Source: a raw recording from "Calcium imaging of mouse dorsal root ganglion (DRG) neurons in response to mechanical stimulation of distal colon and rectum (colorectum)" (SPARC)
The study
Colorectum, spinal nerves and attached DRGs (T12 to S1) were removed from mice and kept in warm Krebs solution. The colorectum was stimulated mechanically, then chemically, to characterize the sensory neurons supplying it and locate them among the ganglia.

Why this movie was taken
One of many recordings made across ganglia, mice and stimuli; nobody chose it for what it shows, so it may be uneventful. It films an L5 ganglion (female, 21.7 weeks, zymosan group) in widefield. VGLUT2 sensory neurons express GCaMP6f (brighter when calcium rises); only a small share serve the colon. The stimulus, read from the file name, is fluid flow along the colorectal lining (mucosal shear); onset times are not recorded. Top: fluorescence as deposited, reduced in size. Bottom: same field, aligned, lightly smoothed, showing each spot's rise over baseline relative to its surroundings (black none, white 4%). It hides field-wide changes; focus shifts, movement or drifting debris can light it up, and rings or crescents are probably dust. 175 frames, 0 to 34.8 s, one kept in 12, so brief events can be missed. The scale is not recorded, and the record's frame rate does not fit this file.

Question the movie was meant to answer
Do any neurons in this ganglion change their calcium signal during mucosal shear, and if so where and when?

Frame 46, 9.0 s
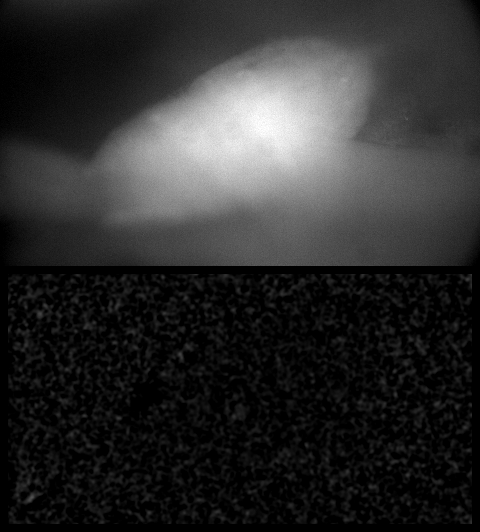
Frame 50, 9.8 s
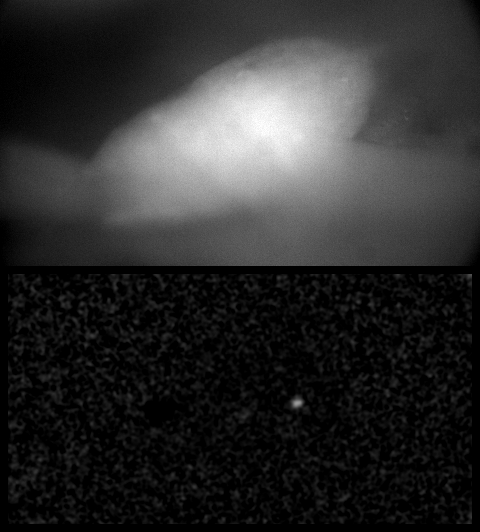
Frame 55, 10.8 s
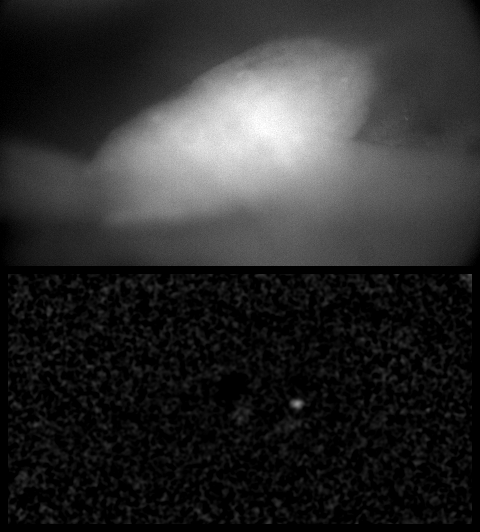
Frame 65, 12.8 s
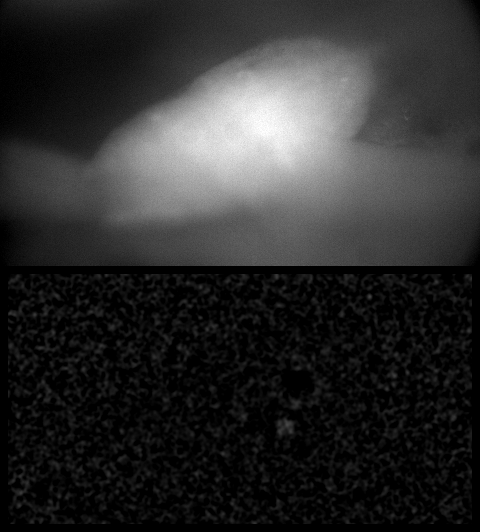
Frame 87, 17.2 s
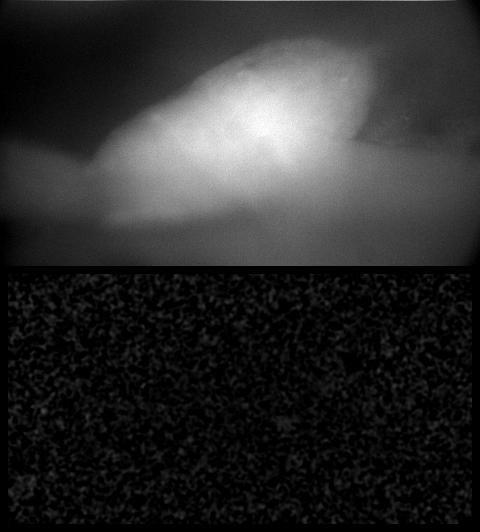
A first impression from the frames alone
Weak sustained calcium rises that last until flow seems to stop. Frames: averaging shows three fixed sites about 0.3-0.5% above their surroundings, from about 8.4, 10 and 14 s. They hold to about 27 s, then sink as the whole field regains the brightness it lost at 5.2 s. Earlier notes found much the same in another shear recording and no sustained rise in two probable distension recordings. Knowledge: slowly adapting afferents fire throughout a steady stimulus, and L5 is not a main colonic ganglion. Inference: these may be out-of-focus somata of shear-sensitive or zymosan-recruited colonic afferents. A fixed offset from stray light should start at 5.2 s at all three sites, and they start later and at different times. A small tissue shift during flow remains possible.

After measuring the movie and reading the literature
A few L5 neurons stay active during colon flow
In one mouse, the same four or five spots in a spinal ganglion that hardly serves the colon brightened a few seconds after fluid apparently began to flow through the colon and stayed brighter until about its end in both of two recordings, while stretching the colon lit none of them clearly.

Colorectal afferents are rare in L5: the nearest survey found 7 of 791 there, all high-threshold muscular, none shear-responsive. What is not known here should come first: flow times are inferred from field steps, there is one mouse and no saline L5 control, and fluid temperature and chemistry were not tested.

The weak plateaus are real. In the main movie D and E exceed nearly all of 500 random sites at 20-27 s; C is clear only over its blurred disc. For these three a delayed rise with gradual decay fits better than a step locked to the 5.2 s dimming; for F and G in this movie it does not.

The decisive evidence is a second shear recording of the same ganglion, Lyr2. Four sites located in the main movie before Lyr2 was opened were measured at the same positions: 4 of 4 exceed all 600 random sites. A blind ranking of Lyr2 puts C, D, E and the new site G first to fourth of 124 maxima. C, a dim wide disc here, is a compact spot of about 3% there, starting at 8.3 s against 8.4 s. Traces match across the two runs even after the common step is removed, at all five sites. The runs are separate: another cell fires at 10 s in one and 17 s in the other.

Artefacts fail. A dark speck drifts past D and E near their onsets, but Lyr2 has no such speck. Two distension recordings dim the field as much and move the tissue more, yet C, D, F and G show no response in either. A response of shear size with latency up to 3 s would nearly always have been found; a slower one, or one limited to the strongest steps, might not. E is slightly positive in both distension movies, so its silence is not claimed.

What drives the cells is inference. Shear without distension is the published definition of a mucosal afferent, and tracing finds a few distal-colon cells in L5. Mucosal afferents are described as giving brief bursts to stroking; a maintained signal under continuous flow is a different stimulus, and the indicator sums spikes above 0.5 Hz. A delay of 3-7 s also suits cooling, chemistry or slow gut movement. Zymosan recruitment is speculation. S1 and L6 shear movies were dominated by movement.

The first reader was right that the sites exist and that shear evokes them; defocus is shown for C only. What is new is a small, repeated L5 shear response in one animal. Next: saline and zymosan L5 with logged valves, warmed fluid and 20 s distension.

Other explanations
1. Stray light or fixed offset from the dimming (about 3%). For: the window matches; in main a plain step suffices for G and F, and F lies on an edge that steps. Against: delayed onsets, step-removed cross-run match, no such plateaus in distension, which dims the field equally.
2. Motion or focus (about 4%). For: a 0.2-0.3 px shift through flow. Against: shifts up to about 2 px in distension do not light these sites; compact 3% spots; no sharpness step.
3. Drifting debris (about 1%). For: passes D and E near their onsets. Against: no moving speck in Lyr2, same sites lit.
4. Spontaneous activity (about 3%). For: A is unrelated to the stimulus. Against: matched timing in two runs.
5. Real calcium driven by PBS temperature or chemistry, gut contraction, pressure or a leak (about 25%). For: 3-7 s latency; PBS is the fluid, and a text search found no stated PBS temperature. Not tested.
6. Non-colonic cells moved with the tissue (about 5%). Against: larger movement in distension without clear response.

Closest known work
Nearest: PMC6513768 (opened). Same: laboratory, preparation, indicator and stimuli; baseline rises by summation above 0.5 Hz. Differs: 7 of 791 afferents were in L5, all high-threshold muscular, none shear-responsive. New here: 4 to 5 L5 sites responding to shear in both runs of one mouse.
PMC7991386 (opened): class definition and rig; no L5 shear cell in the text read.
PMC6288476 (opened), review: mucosal afferents ignore distension and give a brief burst to stroking; zymosan lowers the silent share and raises the high-threshold share. Differs: signal of about 15-19 s under continuous flow.
PMC11263295 (opened): a few scattered distal-colon cells in L5.
Other hits were not opened.

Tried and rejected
- My first draft said five sites were chosen only in Lyr2. Wrong: only G was; C, D, E and F had been seen in the main movie first. Replaced by the reverse test at main-movie positions.
- Calling all five distension-silent: narrowed to C, D, F, G because E is marginal.
- Could processing make it? Not the display panel or its alignment: measurements used the deposited fluorescence in the top panel with independent registration. Averaging over tens of frames made weak sites visible, but random sites got the same averaging. The movie is size-reduced, 8-bit, one frame in 12, so spikes and true onset speed are unknown.
- F as support in the main movie: weak, on an edge.
- Order of onset across runs: intervals too wide.
- S1 and L6 shear as replicates: plateaus locked to displacement.
- Literature searches on sustained shear, zymosan and cold: no direct match in titles or abstracts.

